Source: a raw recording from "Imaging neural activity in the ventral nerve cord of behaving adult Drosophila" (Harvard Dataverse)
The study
The authors open the dorsal thorax of living adult flies to image nerve cord neurons by two-photon microscopy while the tethered animal can move its legs on an air-supported ball.

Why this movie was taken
It is one of many whole trials made to assess the functional properties of DNa01 descending neurons (split-GAL4 SS00731). It was not chosen for its content, and there is no control group. Left: x-z cross-section of the neck connective in an adult female; width 0.208 µm/px, vertical is depth (scale unknown, spots stretched by the optics). Cyan: GCaMP6s (calcium); red: tdTomato (activity-independent); white: both. Cyan rising relative to red reports calcium; shared shifts or changes suggest tissue motion, which is not corrected. Spots are not individually identified, may include other axons, and the fly's left/right is unrecorded. Images are smoothed means of 2 scans. Right: simultaneous infrared side view, one snapshot per frame, so steps and walking direction are not resolved; yellow tint is computed movement; black before 0.8 s means no video. 300 frames, 0.821 s apart, 0-245.4 s. Air puff at 100.8 s; otherwise behaviour is spontaneous.

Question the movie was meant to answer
Does calcium in these axons change with what the fly is doing, and do the axons behave alike or differently?

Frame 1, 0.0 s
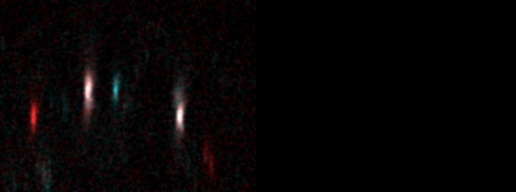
The neck connective carries commands from the fly's brain to the motor circuits of its nerve cord, and this cross-section cuts across a few of its axons. DNa01 neurons are a left-right pair of descending cells, and in other flies the difference in firing between the two sides is related to turning during walking [PMC12279373]. When such a neuron fires, voltage-gated channels admit calcium into the axon. GCaMP6s reports that calcium with a lag of up to seconds, so single spikes or steps will be blurred together. The experiment asks whether this signal follows behaviour, and whether the two sides rise together or separately, as a steering pair might.

At the start, two axons about 19 µm apart carry both GCaMP6s and tdTomato strongly; they are probably the DNa01 pair, though their identity is unconfirmed. A thin profile between them shows almost only GCaMP6s, while a lateral one on each side, the deeper of them faint, shows mainly tdTomato. These differences may reflect unequal expression of the two proteins as much as activity, so one frame cannot tell whether any axon is active. Each axon must be judged against its own later GCaMP6s-to-tdTomato balance. No video exists yet, so the fly's behaviour is unknown.

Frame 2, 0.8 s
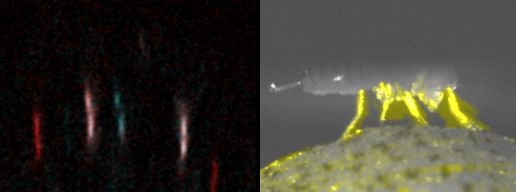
The fly is active as the video begins: computed movement marks all the visible legs and, more weakly, the ball beneath them. Legs and ball moving together fit walking better than grooming in place, though one snapshot cannot show steps or direction.

All the main axons have shifted together, deeper and by less than 1 µm to the same side, and their profiles now look longer or slightly bent. A shared shift like this means the whole neck connective moved, probably pushed by the fly's leg and body movements, and it explains why the thin GCaMP6s-rich profile looks broken into two.

The two bright axons keep roughly their earlier balance of GCaMP6s and tdTomato, with no clear calcium rise in either. That does not show they are silent: the fly may already have been moving at 0.0 s, so the starting balance may not be a resting one, and GCaMP6s is slow. A period of stillness would provide the needed comparison.

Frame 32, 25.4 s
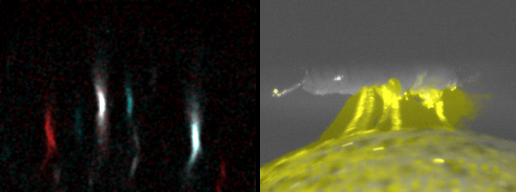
The two bright axons carry different calcium signals during the first movements, then fall and rise together, so they probably receive both separate and shared drive from the brain. From 2.5 s the axon beside the thin GCaMP6s-rich profile gains GCaMP6s relative to tdTomato and stays raised to 7.4 s, while its partner does not. The partner is most tdTomato-dominated at 9.0 s, when the ball is nearly still and the legs at one end are lifted off it, probably forelegs grooming; the first axon falls only a little. With walking resumed, the partner recovers to match the first axon by about 15 s.

When legs and ball stop at 21.3 s, both axons begin to lose GCaMP6s and are tdTomato-tinged by 22.2–23.0 s, as expected if their drive drops and calcium is cleared. By 25.4 s, with legs and ball moving vigorously, the partner is GCaMP6s-rich again and the first axon is back at balance.

Neck motion alone cannot easily explain the early split, because it lasts several seconds, and at 4.1 s both copies of the first axon are GCaMP6s-rich while both copies of the partner are tdTomato-tinged. Alternating rises would suit a steering pair, but turning direction is not visible.

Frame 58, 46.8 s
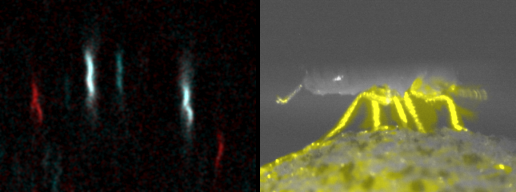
Both bright axons now carry raised GCaMP6s at once, so the pair can rise together as well as separately. The partner, already high at 25.4 s, stays GCaMP6s-rich as legs and ball keep moving through the whole interval. The axon beside the thin profile varies more: it gains GCaMP6s relative to tdTomato at 28.7 s, is more balanced at 32.8 and 39.4 s, and is clearly GCaMP6s-rich again at 46.8 s. This suggests shared drive during movement plus some input of its own, which weakens a strictly alternating steering signal without excluding turns.

The lateral axons stay tdTomato-dominated, so the change is not a general gain in GCaMP6s signal.

The whole connective is displaced repeatedly, doubling several profiles at 36.1 s, then lies shallower and about 2 µm to one side by 46.8 s. The fly then has sharply outlined legs on the ball and a blurred limb held off it; probably this posture change moves the neck. Whether it also drives the first axon's rise cannot be told from one snapshot.

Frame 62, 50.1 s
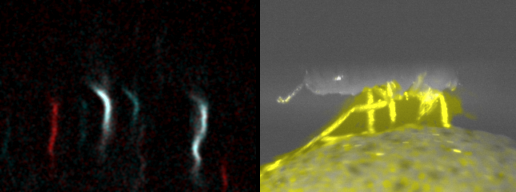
The axon beside the thin profile briefly loses GCaMP6s signal relative to tdTomato and then regains it, while its partner stays GCaMP6s-rich throughout. The first axon is near balance or slightly tdTomato-tinged at 48.4 and 49.2 s, then clearly GCaMP6s-rich again at 50.1 s, when the pair is high together. Legs move throughout, and the ball's texture smears by 49.2–50.1 s, suggesting faster rolling, so the recovery fits renewed drive during vigorous walking, though the partner's steady signal shows no matching step.

The dip may not be calcium alone. The connective is jolted during it: profiles double at 47.6 s, with copies about 6 µm apart, and by 50.1 s all the axons lie deeper and about 3 µm to one side, similarly bent. At 47.6 s the first axon's displaced copy looks less GCaMP6s-rich than its other copy, a difference too quick for GCaMP6s decay, so brief single-axon changes during a jolt must be read with caution.

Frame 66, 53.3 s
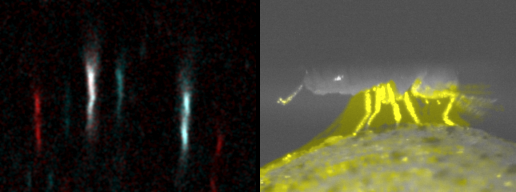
The pair has separated again: the axon beside the thin profile is losing calcium signal while its partner keeps or slightly gains it. The first axon is still GCaMP6s-rich at 50.9 s, slides toward balance at 51.7 s, and is at balance or slightly tdTomato-tinged at 52.5 and 53.3 s. A stepwise fall over two to three seconds fits GCaMP6s decaying after the axon's firing slows, so its drive from the brain has probably weakened.

The connective is still jolted, with axons doubled from 50.9 to 52.5 s, then lying shallower and about 3 µm to one side. Motion explains this loss less well than the 47.6 s dip, because both copies of the first axon are pale at 52.5 s and its single profile remains so at 53.3 s.

Legs move throughout; the ball looks less smeared at 51.7–52.5 s, then smears again. The first axon therefore does not simply follow movement. Unequal drive during walking would suit a turn, but direction remains unseen.

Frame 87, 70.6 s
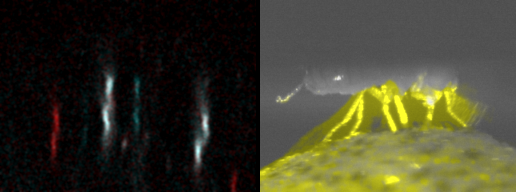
Both bright axons lose calcium signal when the ball nearly stops and regain it when it rolls again, so their drive follows walking better than leg movement in general. At 55.8 s the ball is slowing and both have fallen toward balance; by 58.3–59.1 s, after a two-second halt, both are clearly tdTomato-tinged. The first axon remains so at 62.4 s, when the ball is nearly still again after a short roll and the legs at one end move off it, probably forelegs grooming. This is a low-activity comparison missing at the start.

Recovery is unequal, and the lead then changes hands: the partner is GCaMP6s-rich by 63.2–64.8 s as the ball rolls, while the first axon stays near or below balance until 67.3 s. At 68.1–69.8 s, still walking, the first axon becomes GCaMP6s-rich as the partner slips to balance, and the two match by 70.6 s. The partner probably receives earlier drive, and the exchange within one bout points to separate input to each axon.

Doubling at 59.1 s reflects connective motion, yet both copies of each axon are tdTomato-tinged and the thin profile stays GCaMP6s-rich, favouring a calcium fall. Small, deeper profiles carrying both proteins appear intermittently, probably other neurites shifted into the section.

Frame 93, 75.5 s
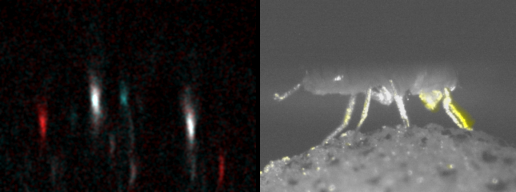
Both bright axons keep strong calcium signals while the fly walks, then begin to lose them together as it stops, another pairing of falling signal with a halted ball. From 70.6 to 73.9 s legs and ball move vigorously and both axons stay mostly GCaMP6s-rich. The ball slows by 74.7 s, when they are still slightly GCaMP6s-rich. By 75.5 s it is essentially still, only a leg at one end shows strong movement, and both axons are near balance with tdTomato-tinged edges.

Their drive has probably dropped, leaving GCaMP6s to decay as calcium is cleared. Unlike the staggered recovery before 70.6 s, this fall looks nearly simultaneous, suggesting a shared walking-related input. One caution is that profiles, doubled through 74.7 s, now merge as the connective steadies, and overlapping scans may whiten their cores. The tinged edges and still GCaMP6s-rich thin profile favour a real but modest fall; its lead or lag relative to stopping remains unresolved.

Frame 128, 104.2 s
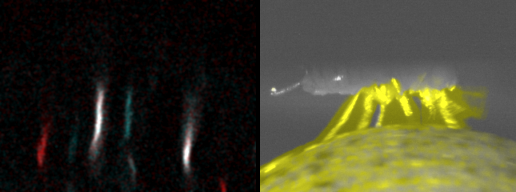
With the fly standing still, both bright axons settle at a low resting calcium level; after the air puff at 100.8 s, calcium rises in both as the fly begins to move, the partner first. The fall from 75.5 s is steep over about three seconds, as expected for GCaMP6s clearing once firing slows, then levels off. From 80.4 to 100.9 s the ball and most legs stay still, apart from small movements near one end of the body, and both axons remain clearly tdTomato-dominated. Measured against this rest, near-balanced profiles still carry raised calcium.

At 99.3 s the connective shifts and doubles the profiles, yet neither axon gains GCaMP6s, so such motion need not mimic activation. At 101.8 s the legs first stir and the partner already rises a little; at 102.6 s it is well up while the first axon is unchanged, and the first axon follows from 103.4 s. By 104.2 s legs and ball move strongly and both are near balance, while the lateral axons stay tdTomato-dominated. The partner's lead of one to two seconds suggests that it receives earlier or stronger drive. The puff may have triggered walking that recruits the pair, or excited it through a sensory route; one puff and this sampling cannot separate these.

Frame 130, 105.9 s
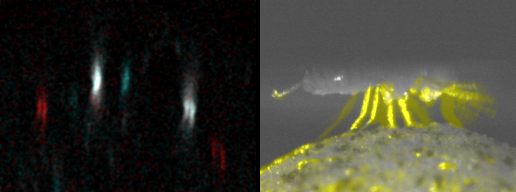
Both bright axons keep gaining calcium after the puff: GCaMP6s moves from near balance at 104.2 s to a modest excess over tdTomato by 105.1 s, and both still hold it at 105.9 s. Although the partner rose first, the two now stand at nearly the same level, so the response as a whole looks shared, as expected for a walking or arousal drive more than for one-sided steering, with only its onset staggered.

The ball is smeared at 104.2 s but sharply textured afterward, so it has probably slowed, while the legs still move strongly and some at one end swing clear of it. The axons may still be driven, or slow GCaMP6s may be reporting firing from the faster bout just before.

The connective shifts shallower, unevenly across the section, and the partner doubles. Both its copies are GCaMP6s-rich, while the lateral axons stay tdTomato-dominated, so motion alone explains the rise poorly.

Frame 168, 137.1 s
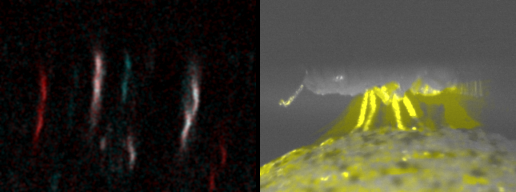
The bright axons fall together after the puff response, then take turns carrying the stronger calcium signal, the clearest sign yet of separate drive. From 106.7 to 110.8 s both decline to tdTomato-dominated rest while the ball is still and the forelegs move off it, probably grooming, so foreleg movement alone does not sustain them.

During short bouts of movement from 113.3 s the first axon gains GCaMP6s and is near balance by 116.5 s, while the partner sinks to its lowest level so far at 119.0 s. The partner starts to recover in the longer bout around 121.5 s, with the first axon still well ahead. At 126.4 s the fly is still and the first axon has slipped from its 123.1 s peak, as expected if calcium is clearing.

The lead then changes hands inside one bout. From 127.2 to 129.7 s both axons rise; by 131.3 s, with legs and ball still moving, the partner is GCaMP6s-rich and the first axon tdTomato-tinged. The partner keeps a smaller lead at 137.1 s during vigorous movement. Motion doubles profiles, yet at 128.8 s both copies of the first axon are GCaMP6s-rich and both of the partner are tdTomato-tinged, and at 130.5 s the copies of each axon again agree. An exchange during walking would suit a change of turning direction, but turning remains unseen.

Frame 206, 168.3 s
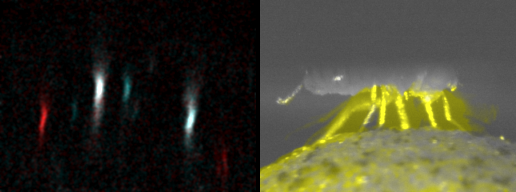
Both bright axons share a long, strong calcium rise during continuous walking, then dip together in a brief halt and recover, so a common drive dominates this interval. Both are GCaMP6s-rich by 142.0 s and largely stay so to 160.9 s, with some of their strongest GCaMP6s excess between 152.7 and 159.2 s, while legs and ball keep moving. This fits repeated firing that adds calcium faster than the axons clear it. Only the first axon eases toward balance at 156.8–157.6 s, while its partner stays high.

At 161.7–162.5 s the fly stops, and both axons lose GCaMP6s; by 163.3 s, when legs and ball have just started again, the first is near balance and its partner tdTomato-tinged. The low signal there therefore follows the pause, and slow GCaMP6s has not yet reported any renewed firing. By 165.8 s the partner is GCaMP6s-rich again and the first axon balanced, as at 168.3 s.

The connective is jolted repeatedly, yet both copies of each axon are GCaMP6s-rich at 147.7 s, and the lateral axons stay tdTomato-dominated, favouring real calcium changes. The partner's larger fall and rise around the pause suggests that some separate input, or a different sensitivity to the shared one, remains.

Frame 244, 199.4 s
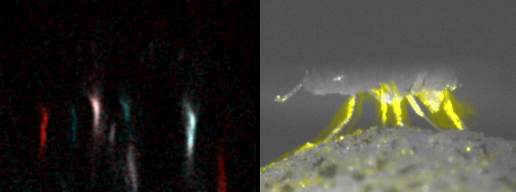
The bright axons rise and fall with two short walking bouts, then separate sharply: the partner becomes strongly active while the first axon stays low. Before the first pause the partner already declines from 169.1 s with legs and ball still moving, while the first axon holds near balance until the fly slows at 172.3 s; both are clearly tdTomato-dominated by 175.6 s. Walking resumes at 177.3 s and both climb steadily, so the mixed picture at 178.9 s is a rise in progress; both reach balance by 181.4 s. They fall again in the pause around 183.8–185.5 s.

A bout at 186.3–188.8 s raises both, the first axon reaching balance at 189.6 s and the partner rising less, and a pause to 192.9 s returns them to tdTomato-dominance.

From 194.5 s legs and ball move again, and mainly the partner gains GCaMP6s: it is GCaMP6s-rich by 195.3 s and clearly so at 199.4 s beside a tdTomato-tinged first axon. At 194.5 s its two displaced copies differ, so motion or a rapid rise between scans could contribute, but the separation lasts about five seconds and survives in single profiles. Separate drive, perhaps turning, seems likely; the ball then looks slow, so the signal may partly outlast the bout.

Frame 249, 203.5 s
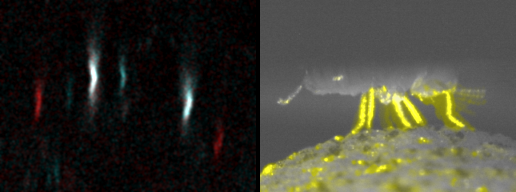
The first axon now joins its partner in raised calcium, so the one-sided state at 199.4 s becomes shared activity as walking intensifies. The first axon is still tdTomato-tinged at 200.3 s, when legs sweep and the ball smears, but reaches balance or a slight GCaMP6s excess by 201.1 s and stays near there through 203.5 s. Its drive from the brain has probably strengthened. The partner remains GCaMP6s-rich throughout, so it again leads, as in the recovery before 70.6 s. It may be recruited more easily, or a turn may have preceded straighter walking, but direction is unseen.

The slow ball at 199.4 s was only a brief lull, so the partner's signal then need not have been outlasting a finished bout. By 203.5 s the ball's texture is sharp again, yet both axons keep their signal.

The neck connective is jolted hard, bending and doubling profiles at 201.1 s, but both copies of the first axon have lost their tdTomato tinge by 201.9 s and the lateral axons stay tdTomato-dominated, favouring a real calcium rise.

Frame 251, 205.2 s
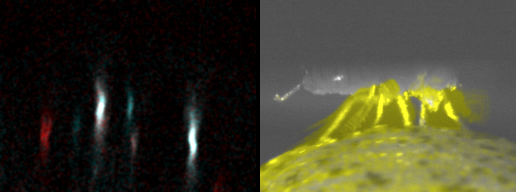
Both bright axons hold their raised calcium as the fly walks harder, so the shared drive that emerged by 203.5 s appears to persist. The partner stays GCaMP6s-rich, while the axon beside the thin profile remains near balance or slightly above it. The ball's texture smears at 204.4 and 205.2 s as the legs sweep widely, suggesting faster rolling than at 203.5 s, yet neither axon shows a clear matching step. Firing may already be sustained, or slow GCaMP6s may not yet report extra spikes.

The neck connective is jolted between scans at 204.4 s, splitting each bright axon into two dimmer copies, then lies deeper and 1–1.5 µm to one side. The two copies of each axon carry the same balance of GCaMP6s and tdTomato, so this jolt moved the axons without altering their apparent calcium. The brighter single profiles at 205.2 s mostly reflect scans overlapping again, because tdTomato brightens too and the lateral axons stay tdTomato-dominated.

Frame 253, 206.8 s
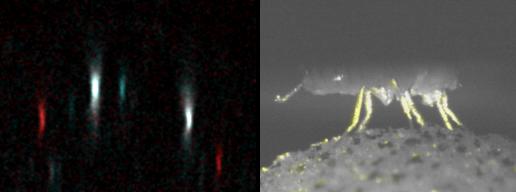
The fly has just stopped walking, but both bright axons still carry raised calcium, as expected if GCaMP6s outlasts the firing of the bout. Legs still sweep at 206.0 s while the ball's texture sharpens; by 206.8 s the ball is almost still and the legs stand on it with little movement. The first axon stays slightly GCaMP6s-rich, perhaps a little more than at 205.2 s. Its partner, GCaMP6s-rich through 206.0 s, is nearer balance at 206.8 s, with a faint tdTomato tinge above its core. The partner may be starting to clear calcium first, but one frame is too little to establish that. If the halt lasts, both should become tdTomato-dominated within seconds, as at earlier pauses; persistence would suggest continuing drive without walking.

The neck connective shifts shallower, still bending and splitting profiles at 206.0 s, then steadies into straight single profiles as the legs settle, supporting limb movement as the source of the jolts.

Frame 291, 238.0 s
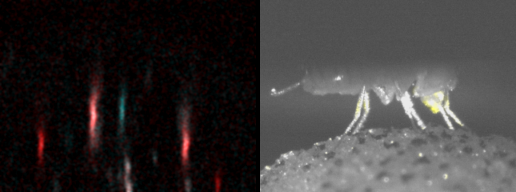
With the fly standing still, both bright axons clear their calcium and return to the tdTomato-dominated resting state, but at very different rates. The partner is already tdTomato-dominated by 211.7 s, confirming that it began clearing first. The axon beside the thin profile still has a near-balanced core then, turns tdTomato-tinged by 222.4 s and is clearly tdTomato-dominated only by 233.1–238.0 s. Its excess over rest takes about 10 s to halve, against about 2.5 s in the partner.

After the halts at 74.7 and 105.9 s this same axon halved its signal within about 2.5 s, so it is able to clear calcium quickly. Its long tail therefore most probably means that weak drive continued, on this side only, after walking stopped. My prediction that both would fall within seconds held only for the partner.

The thin profile stays GCaMP6s-rich, so the loss is not general. The connective bends at 217.5 s and lies deeper by 238.0 s, bringing deeper neurites into the section, although the legs and ball are nearly still. Limb movement is therefore not its only mover. The part moving beneath one end of the body, possibly the proboscis, is a good candidate, because the connective's small depth shifts tend to follow that part's movement from frame to frame.

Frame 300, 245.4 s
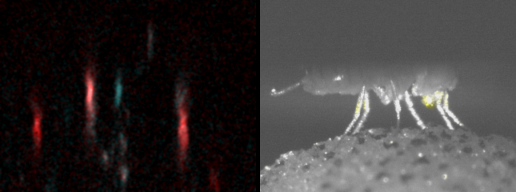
Both bright axons stay at rest, tdTomato-dominated to the end of the trial, so their drive from the brain probably remains low while the fly stands on a nearly still ball. The part under one end of the body, possibly the proboscis, keeps moving without a clear GCaMP6s gain in either axon, so this movement alone does not noticeably recruit them. By 244.6 s one middle leg shifts apart from its neighbour, also without a rise, though the trial ends too soon afterward for slow GCaMP6s to exclude one.

The neck connective still shifts, splitting profiles at 239.7–241.3 s, yet both copies of each bright axon stay tdTomato-tinged. This again shows that displacement need not mimic activation, and that the connective can move without walking.

Across the trial, calcium in the pair generally rises with walking and falls at rest, but the axons sometimes separate. That fits shared walking-related drive plus some separate input; whether the separate part is steering remains untested without turning direction.

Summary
DNa01 descending neurons carry commands from the brain through the neck to leg motor circuits. Firing admits calcium into their axons, which GCaMP6s reports with a lag. The two bright axons, probably the left-right DNa01 pair, share a signal that rises with walking and clears at rest, trailing the ball's movement by roughly one to two seconds. Both are GCaMP6s-rich during vigorous movement at 50.1 s and 142.0–160.9 s, and tdTomato-dominated during the halts at 80.4–100.9 s and 238.0–245.4 s; short halts at 22, 58, 162 and 184 s each bring a shared dip. Against that rest, the pair at 0.0 s probably already carried raised calcium. After the air puff at 100.8 s the partner rises from 101.8 s, one to two seconds before the first axon (beside the thin profile); both are raised by 105.1–105.9 s, then fall by 110.8 s as the fly stops. They also separate: the first axon leads at 4–11 s and 115–128 s, the partner at 131–137 s and 195–200 s. Shared walking-related drive plus some separate input would explain this. Body movement repeatedly displaces the connective, so brief changes are less certain than sustained ones.

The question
The movie answers partly. Calcium in these axons does change with behaviour: compare walking at 50.1 and 203.5 s with standing at 80.4–99.3 and 245.4 s. Lateral axons stay tdTomato-dominated, so tissue motion explains these sustained changes poorly. Foreleg movement off a still ball, as at 107–111 s, does not sustain the signal, so it follows walking more than leg movement. The pair behaves mostly alike, but not always: 8–11, 116–120, 131 and 199 s show one axon raised without the other. In other flies the firing difference between the two DNa01 cells is related to turning [PMC12279373], but here direction is unseen, so that reading is untested. Also open are whether calcium precedes or follows walking, because sampling and GCaMP6s are slow, and whether the puff acts directly or through movement. The axons' identity is unconfirmed, and this is one fly and one trial.

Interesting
First, one axon can stay active after walking stops. After the 206.8 s halt the partner is tdTomato-dominated by 211.7 s, the first axon clearly so only by 233.1–238.0 s. Slow clearance is unlikely, because the same axon halved its signal within about 2.5 s after the halts at 74.7 and 105.9 s; weak one-sided drive during standing fits better. I am sure of the difference and fairly confident that clearance is not the cause. Electrical recording from the pair during halts would test it.

Second, one axon can stay low through walking while its partner is high, and the lead can change hands within a bout. The first axon stays tdTomato-tinged from 194.5 to 200.3 s beside a GCaMP6s-rich partner, and the lead passes between them at 68–69 and 129.7–131.3 s with legs and ball moving. Turning is the obvious candidate. The exchanges are clear, the cause a guess; continuous ball tracking with faster imaging would test it.

Third, the connective moves while the fly stands, and its depth shifts tend to follow, frame by frame, the movement of a part beneath one end of the body, possibly the proboscis (76–100 and 207–245 s). Proboscis or gut movement may pull the neck. The displacement is clear and the link moderate; filming the proboscis while evoking extension with sugar would test it.

